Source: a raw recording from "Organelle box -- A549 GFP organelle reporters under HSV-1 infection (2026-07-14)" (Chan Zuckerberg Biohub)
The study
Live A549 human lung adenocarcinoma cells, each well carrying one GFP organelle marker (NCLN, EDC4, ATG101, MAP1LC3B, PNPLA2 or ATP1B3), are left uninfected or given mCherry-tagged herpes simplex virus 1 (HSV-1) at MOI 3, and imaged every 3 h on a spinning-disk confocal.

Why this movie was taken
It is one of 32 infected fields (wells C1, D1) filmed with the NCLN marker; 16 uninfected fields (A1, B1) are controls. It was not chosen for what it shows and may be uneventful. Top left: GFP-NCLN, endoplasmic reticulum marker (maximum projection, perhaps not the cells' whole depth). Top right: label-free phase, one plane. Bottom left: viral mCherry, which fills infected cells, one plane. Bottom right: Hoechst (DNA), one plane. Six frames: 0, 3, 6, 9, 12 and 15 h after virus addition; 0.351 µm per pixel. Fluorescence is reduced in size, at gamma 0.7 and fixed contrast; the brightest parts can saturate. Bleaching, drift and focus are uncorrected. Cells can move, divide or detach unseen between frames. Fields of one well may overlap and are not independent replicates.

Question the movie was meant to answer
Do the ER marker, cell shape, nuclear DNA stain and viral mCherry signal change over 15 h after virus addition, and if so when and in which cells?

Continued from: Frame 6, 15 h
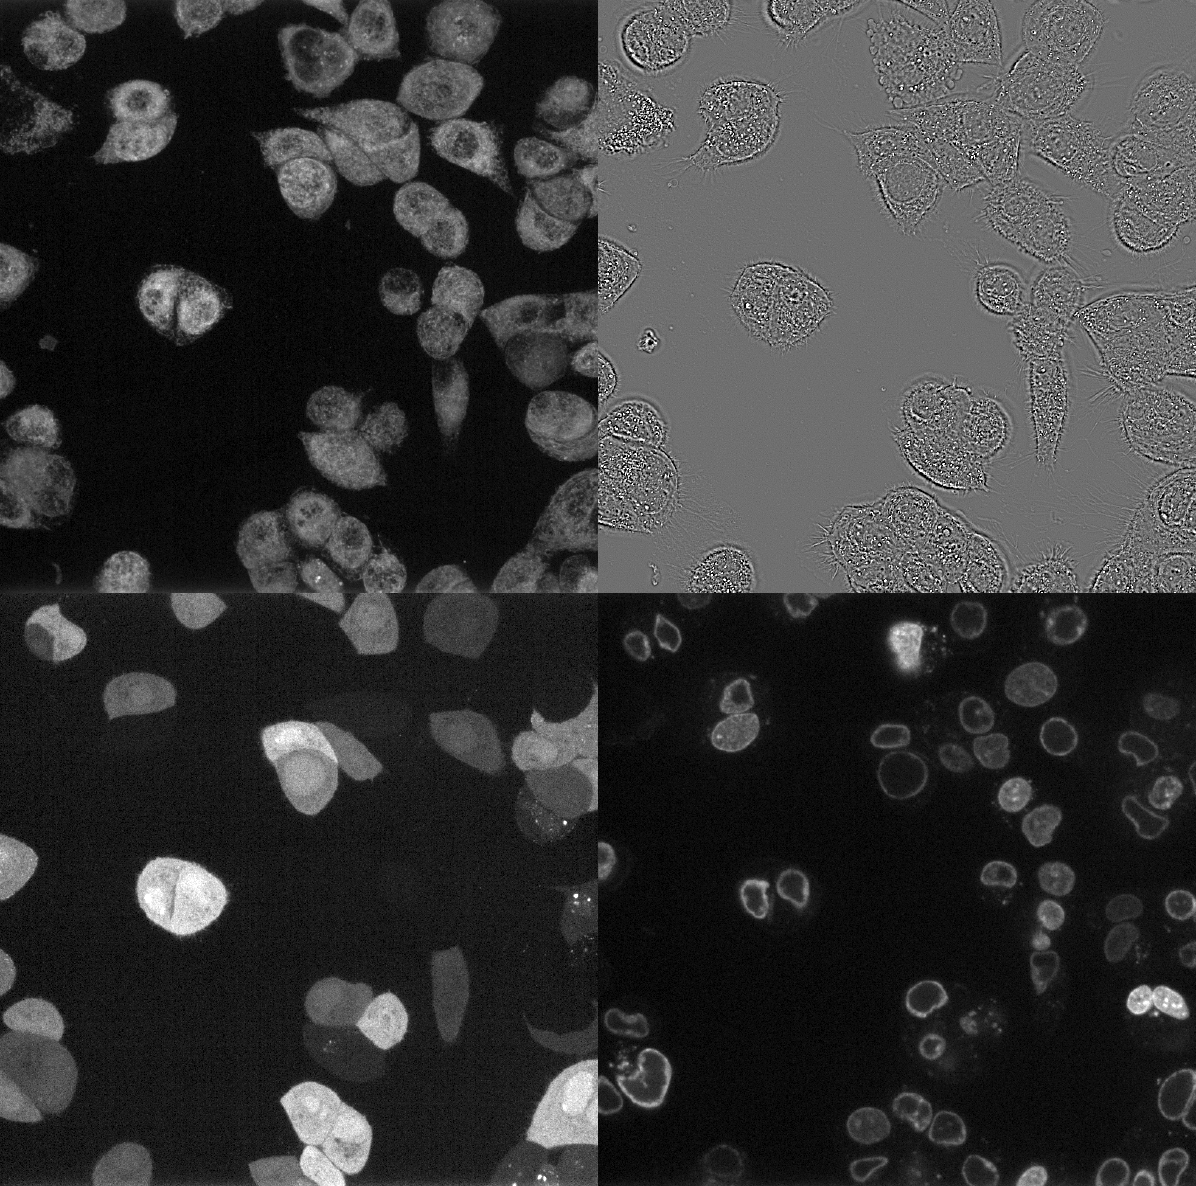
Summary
HSV-1 turns the nucleus into its replication site, and these A549 cells entered that state at different times. At 0 h they formed flat islands with textured nuclei and no detectable viral mCherry. By 3 h the left cell of the isolated pair and one bottom-edge cell expressed it weakly, a few others showed traces, and the pair's nuclei had begun to hollow, probably as replication compartments pushed chromatin to the envelope. About twelve cells were positive at 6 h, somewhat over twenty at 9 h, thirty at 12 h and nearly forty at 15 h. Hollowing and first detectable mCherry usually fell within about one 3 h interval, in either order. Meanwhile the islands contracted and broke into rounded clusters, including cells without detectable mCherry; cells covered about 61% of the field at 0 h and less than 40% at 15 h. GFP-NCLN reorganised most clearly in the pair: packed at 3 h, perinuclear at 6 h, then patchy, with dark areas that mostly overlie the hollow nuclei. The pair blebbed at 12 h, then lost its blebs; its cells stayed attached and did not visibly lyse.

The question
Largely yes, except for the ER. Viral mCherry and nuclear DNA change clearly: mCherry rises from 3 h in the pair, then in successive cells through 15 h, and most strongly positive cells acquire rim-like Hoechst, best seen at 9–15 h. Three uninfected fields show no mCherry rise, keep textured nuclei and still contain mitoses. Cell shape also changes from 3 h. Cover fell in two other infected fields as well, but rose from 60–70% to about 80–85% in the uninfected ones, so contraction goes with virus addition rather than culture stress. Cells without mCherry contract too, so early infection and signals from neighbours remain unseparated. The ER marker shows no uniform change in pattern. GFP within cells dimmed by about 36%, against 10–28% in the uninfected fields, so bleaching or ordinary drift could explain part of it and loss of marker or thicker, rounded cells the rest. Three-hour sampling and single-plane mCherry and Hoechst limit the ordering of events, and late onsets could be second-round infections.

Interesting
1. Several of the most Hoechst-bright nuclei, near the top and right, stay textured and their cells lack clear mCherry at 15 h, whereas the early pair was dim at 0 h and isolated. In other work, cells soon after mitosis, with low geminin, and cells with few neighbours more often start HSV-1 expression (PMC5676043), so bright nuclei may be G2 cells. Dye uptake or Hoechst hindering viral DNA synthesis could also contribute, and hollowing itself dims nuclei. Confidence is low to moderate. Test by ranking nuclei at 0 h against infection time across fields, varying the Hoechst dose and adding a cell-cycle reporter.

2. Some weakly positive cells near the right and bottom edges contain bright mCherry puncta, from 6 h at the right edge. Most lie over hollow nuclei in the imaged plane, as does one spot in the pair's left cell, which favours nuclear bodies or viral assemblies over lysosomes or engulfed debris. The overlap is clear in several cells; the identity is not. Test with z-stacks, capsid staining and LysoTracker.

3. In the pair and the gap-edge cells, mCherry is often brighter over the hollow nucleus, in the pair about 1.2–1.5 times the cytoplasm at 6–15 h. Freely diffusing reporter may fill an enlarged nucleus containing fewer excluding organelles, or be retained there. Confidence is moderate. Test with z-stacks, photobleaching recovery and a viral polymerase inhibitor.

